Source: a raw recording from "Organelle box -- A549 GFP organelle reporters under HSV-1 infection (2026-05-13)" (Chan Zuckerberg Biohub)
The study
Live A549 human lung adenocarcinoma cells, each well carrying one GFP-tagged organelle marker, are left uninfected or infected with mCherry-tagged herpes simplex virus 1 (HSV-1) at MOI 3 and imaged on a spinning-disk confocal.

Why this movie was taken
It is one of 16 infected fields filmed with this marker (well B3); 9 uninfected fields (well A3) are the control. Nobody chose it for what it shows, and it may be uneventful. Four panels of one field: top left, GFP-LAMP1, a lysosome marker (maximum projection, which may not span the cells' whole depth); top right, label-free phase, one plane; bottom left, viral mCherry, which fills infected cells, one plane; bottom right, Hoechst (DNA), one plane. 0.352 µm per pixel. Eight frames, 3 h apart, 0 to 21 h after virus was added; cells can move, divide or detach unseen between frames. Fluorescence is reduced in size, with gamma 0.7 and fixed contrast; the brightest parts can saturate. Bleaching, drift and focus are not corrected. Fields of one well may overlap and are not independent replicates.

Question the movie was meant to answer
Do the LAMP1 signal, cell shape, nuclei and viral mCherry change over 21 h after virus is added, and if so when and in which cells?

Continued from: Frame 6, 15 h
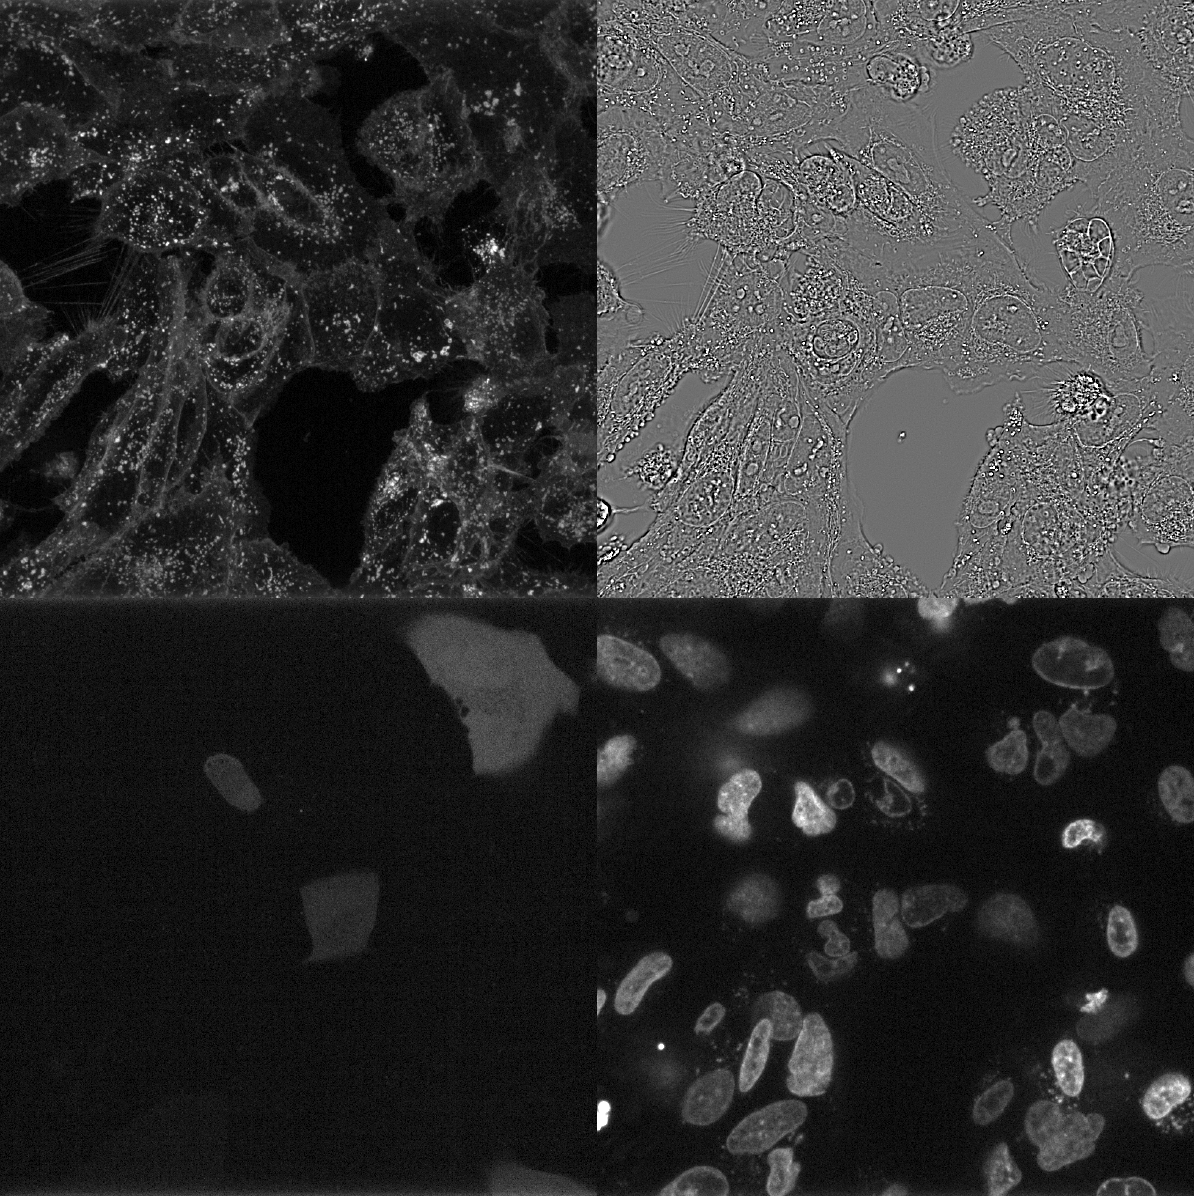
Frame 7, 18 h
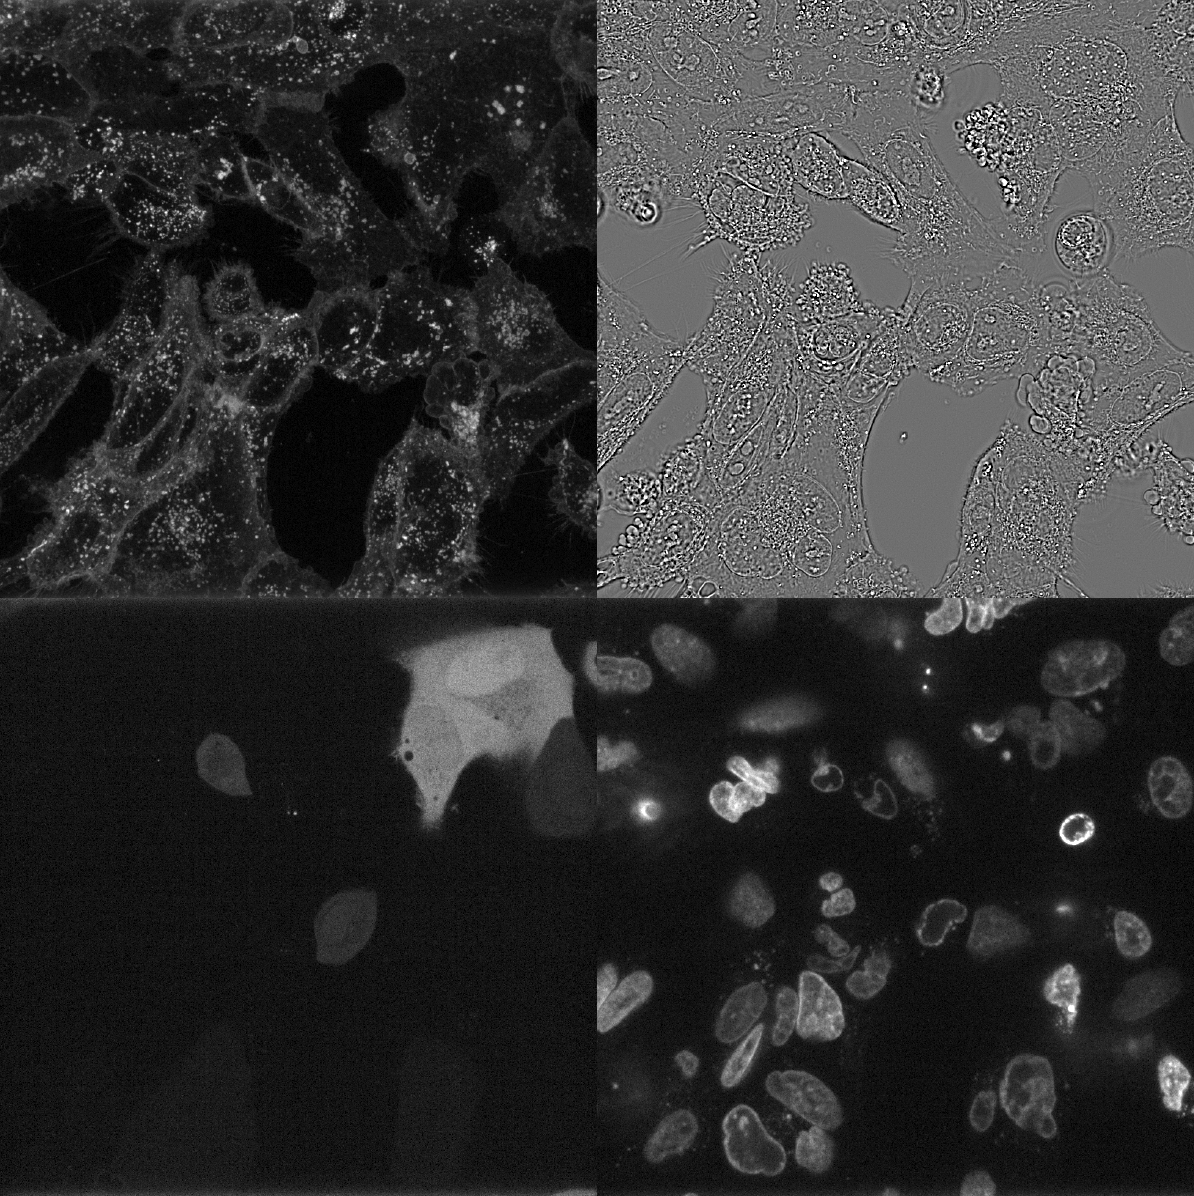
Viral expression deepens and spreads unevenly between 15 and 18 h. mCherry in the upper-right flat cell brightens strongly, especially over its large nucleus, and now extends at nearly equal intensity across the neighbouring lobed nuclei. Cell fusion could explain this, but independent expression or overlap could too. Not all of that neighbouring cluster merged: a blebbing, mCherry-dark body with a condensed crescent of DNA now lies against the flat cell, probably the remains of one of its cells. A cell on the other side begins weak expression and keeps its fine LAMP1 puncta. Faint mCherry also marks two cells near the bottom, both with rimmed, partly cleared nuclei. The cell above the gap has contracted to a lens and its nucleus is now a sharp Hoechst ring, strengthening the chromatin-margination reading, although its mCherry rises only slightly.

Death still proceeds without detectable mCherry. The jagged-DNA cell now blebs, with crowded LAMP1 beside the blebs and fragmented chromatin, favouring death over mitosis. The foamy cell has rounded around an intensely condensed ring.

Retraction widens the sheet's gaps. LAMP1 shows no collapse across the field, but in the strongest mCherry area puncta remain about half as dense as in mCherry-dark cells, with several coarse clumps.

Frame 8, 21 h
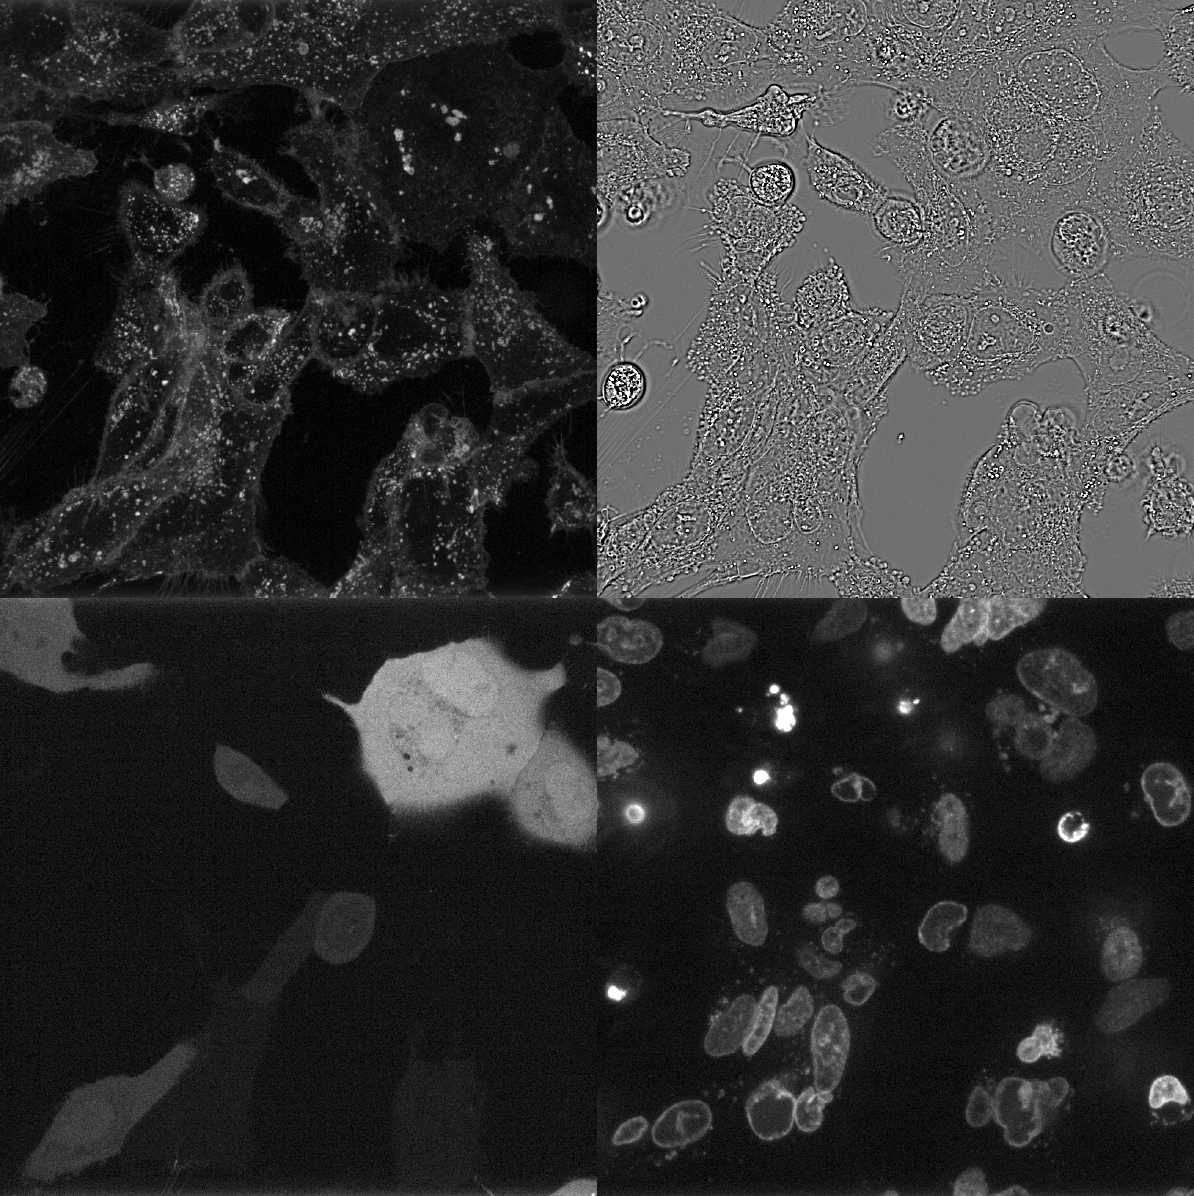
Viral expression spreads to more cells between 18 and 21 h, but expression and death remain largely uncoupled. The upper-right flat cell brightens and spreads into the adjacent gap, showing that strong mCherry need not bring rounding. Its mCherry runs almost evenly around the large nucleus and the whole lobed group, strengthening the case for fusion without proving it. The neighbour on its other side brightens sharply but keeps a distinct border and has a rimmed nucleus. A spindle cell at the lower left also becomes positive, with a dimmer elongated cell beside it, and a cell at the upper-left corner, only a faint sliver at 18 h, is now clearly bright.

LAMP1 changes along with strong expression. In the brightest cell small puncta are sparse, leaving a few coarse clumps, and the brightening neighbour follows: about 30 puncta at 18 h become about 11, the largest clumps more than doubling in area. Lysosome clustering or fusion could explain this; dilution as a cell spreads would not enlarge the clumps. mCherry-dark and weakly positive cells stay punctate.

Meanwhile, three mCherry-dark cells at the left have shrunk or rounded around dense or fragmented DNA, consistent with apoptosis. Uninfected fields also contain condensed or fragmented nuclei at this time, so bystander death, infection without detectable reporter and unrelated stress all remain possible.

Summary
HSV-1 expresses and replicates its genome in the nucleus while A549 cells at first maintain adhesion, migration and lysosomal traffic. From 0 to 6 h the sheet crawled into a gap, cutting cell-free area from about 14% to 7%, and LAMP1 marked scattered puncta. Scattered cells condensed their DNA from 3 h, before detectable mCherry. Gaps opened locally at 9 h; by 12 h the sheet was withdrawing and leaving retraction fibres, and by 21 h about 25% of the field was bare.

Viral mCherry appeared at 12 h in a compact oval cell, a cell at the lower-right edge and, more weakly, a rounded cell above the original gap. It filled a flat upper-right cell at 15 h, brightened strongly there by 18 h, and marked more cells by 21 h. Several positive cells had Hoechst rims around hollow nuclei, probably because replication compartments displaced chromatin, as reported for HSV-1 [PMC6832731]. Positive cells could be flat, spindle-shaped or compact, and the rounded cell re-spread at 15 h before contracting again. Meanwhile, mCherry-dark cells shrank around condensed or fragmented DNA. LAMP1 stayed punctate in most cells but was sparse in the brightest area from 15 h, and coarse clumps dominated there by 21 h.

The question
Largely answered, with limits on cause. mCherry clearly changes, from none through 9 h to a few cells at 12 h and a larger minority at 21 h. Another infected field showed it at 9 h; onset is known to vary by hours between cells [PMC5671993]. Nuclei change too: hollow, rimmed nuclei accompany expression in several cells from 12 h, although some rimmed nuclei lack mCherry, and none so sharply emptied was evident at 21 h in two uninfected fields viewed closely. Cell shape and sheet continuity change from 9 h, in positive and dark cells alike. Two other infected fields also first closed and then reopened (to about 35% bare), whereas three uninfected fields mostly closed, from 38-47% to 14-19% bare. This supports a link between retraction and infection, though the uninfected fields began sparser. Death cannot be assigned to virus: condensed, fragmented and vacuolated cells occur in uninfected fields too. LAMP1 brightness per cell area falls about 40% here but 30-40% in uninfected fields, so that fading is not a viral effect and may be bleaching. The local change is different: at 21 h strongly mCherry-positive areas hold about 16 puncta per 1000 µm², against about 51 in dark areas, and larger ones. A second infected field shows the same tendency, but the few strong cells in a third do not.

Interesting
First, the flat upper-right cell may have fused with neighbours. Its mCherry enclosed two nuclei at 15 h, stopping beside a dark cluster with lobed nuclei, and by 18 h surrounded the lobed nuclei as well. Part of that cluster apparently died instead, as a blebbing dark body, so the loss of its dense LAMP1 puncta is not evidence for fusion by itself. Fusion is reported to be rare in HSV-1 infections [PMC5962101]; confidence is moderate at best. Frequent imaging with a membrane dye, or mixing cells carrying different cytosolic labels, would test it.

Second, early expression did not predict strong expression. The oval cell switched on among the first and its mCherry roughly doubled by 21 h, yet it stayed dim; the cell above the gap rose until 15 h and then nearly levelled off; the flat cell, barely positive at 12 h, became far brighter. One-plane imaging and cell thickness limit the comparison, and limited or stalled expression is a guess. Single-cell tracking with staining for early and late viral proteins would help.

Third, lysosomes coarsened as expression became strong. The cell beside the flat one kept about 30 fine puncta while weakly positive at 18 h, then held about 11, including much larger clumps, once bright at 21 h. This is two neighbouring cells, so confidence is moderate; imaging several lysosome markers in cells sorted by mCherry would test whether lysosomes cluster, fuse or lose LAMP1.

